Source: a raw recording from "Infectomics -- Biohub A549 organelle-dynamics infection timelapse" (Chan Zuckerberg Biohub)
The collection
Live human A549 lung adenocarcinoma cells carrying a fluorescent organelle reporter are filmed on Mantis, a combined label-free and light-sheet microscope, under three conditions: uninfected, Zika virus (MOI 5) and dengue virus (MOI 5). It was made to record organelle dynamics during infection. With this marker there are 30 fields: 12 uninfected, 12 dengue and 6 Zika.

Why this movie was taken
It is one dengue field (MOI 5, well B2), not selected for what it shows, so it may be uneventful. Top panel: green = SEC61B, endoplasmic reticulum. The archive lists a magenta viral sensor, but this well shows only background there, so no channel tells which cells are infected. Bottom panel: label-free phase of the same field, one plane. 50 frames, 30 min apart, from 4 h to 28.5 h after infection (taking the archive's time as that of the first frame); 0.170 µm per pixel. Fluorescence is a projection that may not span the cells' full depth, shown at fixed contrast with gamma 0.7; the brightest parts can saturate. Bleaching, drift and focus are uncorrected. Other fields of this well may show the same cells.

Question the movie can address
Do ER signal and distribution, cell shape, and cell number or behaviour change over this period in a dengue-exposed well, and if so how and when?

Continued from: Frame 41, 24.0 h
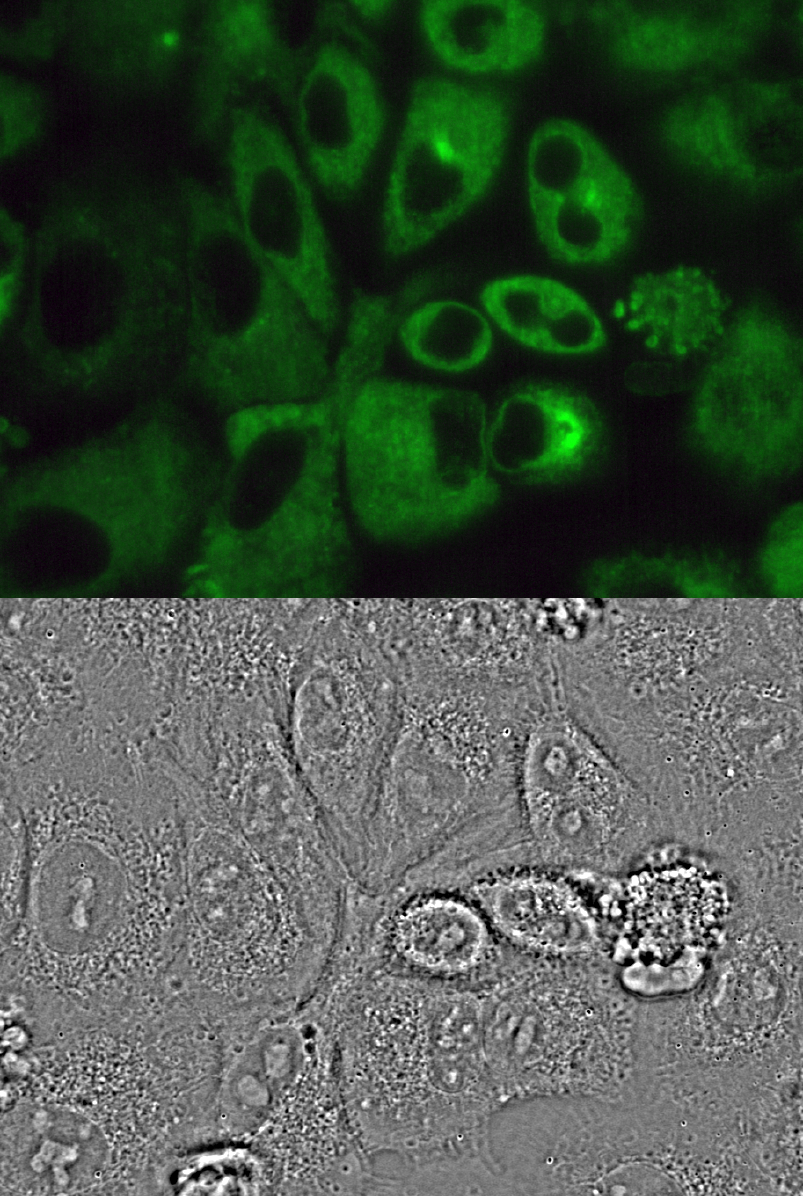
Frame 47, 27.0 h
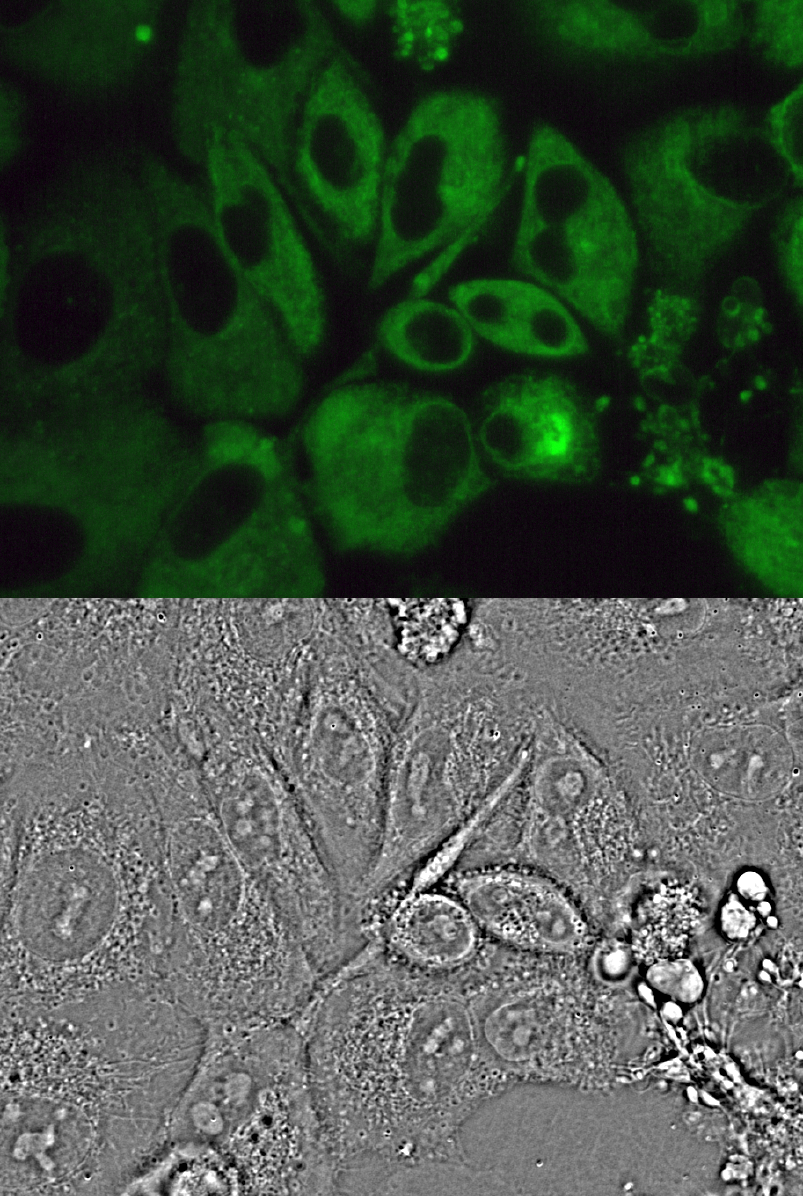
Cell loss is accelerating: two more cells die, again in a form that suggests apoptosis. The lower right-edge cell, beside the dead binucleate one, is still spread with its nucleus visible at 24.5 h; by 25.0 h it is a contracted, blebbing body. It then breaks into SEC61B-positive pieces and, by 27.0 h, a beaded trail, though a further dying cell at the right edge may contribute. The upper-edge cell keeps an intact nuclear outline until 26.0 h and is blebbed by 26.5 h. The first had held a compact juxtanuclear ER density until about 17.5 h, which had spread into an even field by 19 h, so death did not directly follow a visible ER mass. Uninfected fields show no comparable wave, so dengue cytopathology is more likely than imaging stress alone, though nearby death need not be causal.

The flanking cell's smaller daughter keeps its juxtanuclear ER focus through the focal dimming at 25.5–26.0 h, so this is a durable reorganisation, possibly viral, whereas the earlier daughter's patch fades. A long ER-containing process, probably from the fragment-shedding cell, thins near its base while its far part thickens, suggesting a stretched tail. The spindle cell's compact daughters survive.

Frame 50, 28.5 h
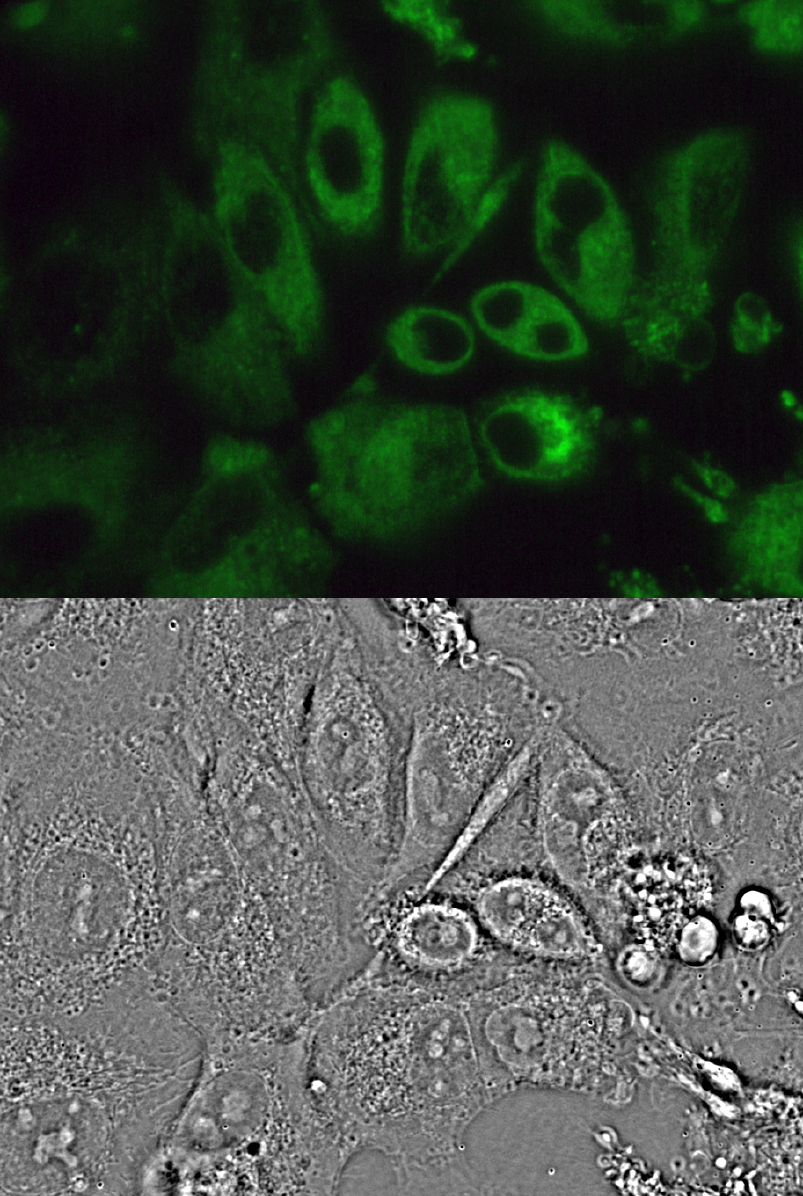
The flanking cell's smaller daughter keeps its dense juxtanuclear ER to the end, but remodels it: the compact focus at 27.0 h opens by 27.5 h into a crescent of coarse strands cupping the nucleus. Renewed focal dimming elsewhere may contribute. This could be a viral membrane factory or ER gathered around a Golgi-centrosome region.

The dead cells keep breaking down. The beaded trail shrinks to a few SEC61B-positive pieces, the binucleate cell's remains balloon into nearly ER-free blebs, and the upper-edge body draws out into a beaded string. More fragments enter from the lower edge by 28.5 h, perhaps from another death. The spread right-hand cell narrows around its nucleus but keeps its nucleoli, so contraction or migration is more evident than death.

The spindle cell's daughters remain compact after about 11 hours. Overall, proliferation dominates until about 21.5 h and death after 23 h. Uninfected fields keep dividing to 28.5 h without a comparable wave of death and without the mid-course rise in juxtanuclear ER densities, so both changes are probably dengue-linked, although no marker shows which cells are infected.

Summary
SEC61B marks the ER membrane where A549 cells make secretory and membrane proteins, and where dengue is known from other work to translate and replicate. From 4 to about 6.5 h, spread cells crawl, close gaps and carry ordinary, nucleus-centred ER with them. From 7 to 21.5 h, division dominates: cells round, ER clears the spindle region, and daughters rebuild ER-rimmed nuclei and usually flatten within a few hours. Clear divisions finish near 7.5, 12, 13, 17 and 21 h, the second and fourth from binucleate cells. Between about 14 and 21 h several cells also gather ER into compact juxtanuclear densities, most of which later fade. One cell dies by blebbing at 16.5 h. From 23 h, death dominates: a third binucleate cell blebs at 23 h, its neighbour at 25 h and an upper-edge cell at 26.5 h, in a form suggesting apoptosis. By 28.5 h, debris and reopened substrate lie among survivors. One daughter, born by 21 h, keeps dense juxtanuclear ER.

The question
Largely yes for this well, with limits. Cell behaviour changes from migration and division (7–21.5 h) to repeated death and lost cover (23–28.5 h). Other dengue fields begin dying at about the same time, whereas three uninfected fields keep dividing to 28.5 h without a comparable wave, so imaging stress alone is unlikely. ER distribution shifts: compact juxtanuclear densities rise about 2.5-fold between 8–10.5 h and 14–21 h here and also rise in other dengue fields, but not in the uninfected ones over that period. Whole-field SEC61B signal falls to about 55% of its 4–6 h level by the end, against 65–86% in uninfected fields; bleaching and focus explain part, and lost cover much of the rest. Shape changes mainly accompany migration, mitosis and death. In a sensor-carrying dengue well at the same MOI most nuclei contain the sensor by about 15 h, so many cells here are probably infected, but none is identified, wells are few and edge crossings prevent a reliable count.

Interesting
1. Two binucleate cells divide bipolarly (11.5 and 16.5 h), each daughter initially showing one nuclear space. Chromosome pooling and tetraploid-like daughters are likely (moderate confidence). One 17 h daughter shows two nuclear profiles from 18.0 h, on and off, but one joined crescent at 17.5 and 22 h, so lobes of a bent nucleus are likelier than two nuclei. Binucleate cells also occur in uninfected fields. A histone reporter and DNA-content measurement would test this.

2. Those 17 h daughters remain compact for 11 hours while others flatten. The delay is certain; its cause, perhaps weak adhesion, altered ploidy, infection or crowding, is unknown, and similarly thick cells occur in uninfected fields. Paxillin and actin imaging with later viral-antigen staining could separate these.

3. Juxtanuclear ER densities build from about 13 h, peak near 19–20 h and are looser by the end, matching in timing the perinuclear ER rise seen in other live dengue-infected cells (PMC9640912). The flanking cell's density loosens at mitosis (20.5 h), then one re-forms in its smaller daughter by 21.5 h and persists. A dengue-linked shift is likely across the field (moderate confidence); whether each density is a viral factory or centrosome-guided ER is open (low confidence). Staining for dsRNA, NS3, Golgi and centrosome, plus correlative electron microscopy, would distinguish them.

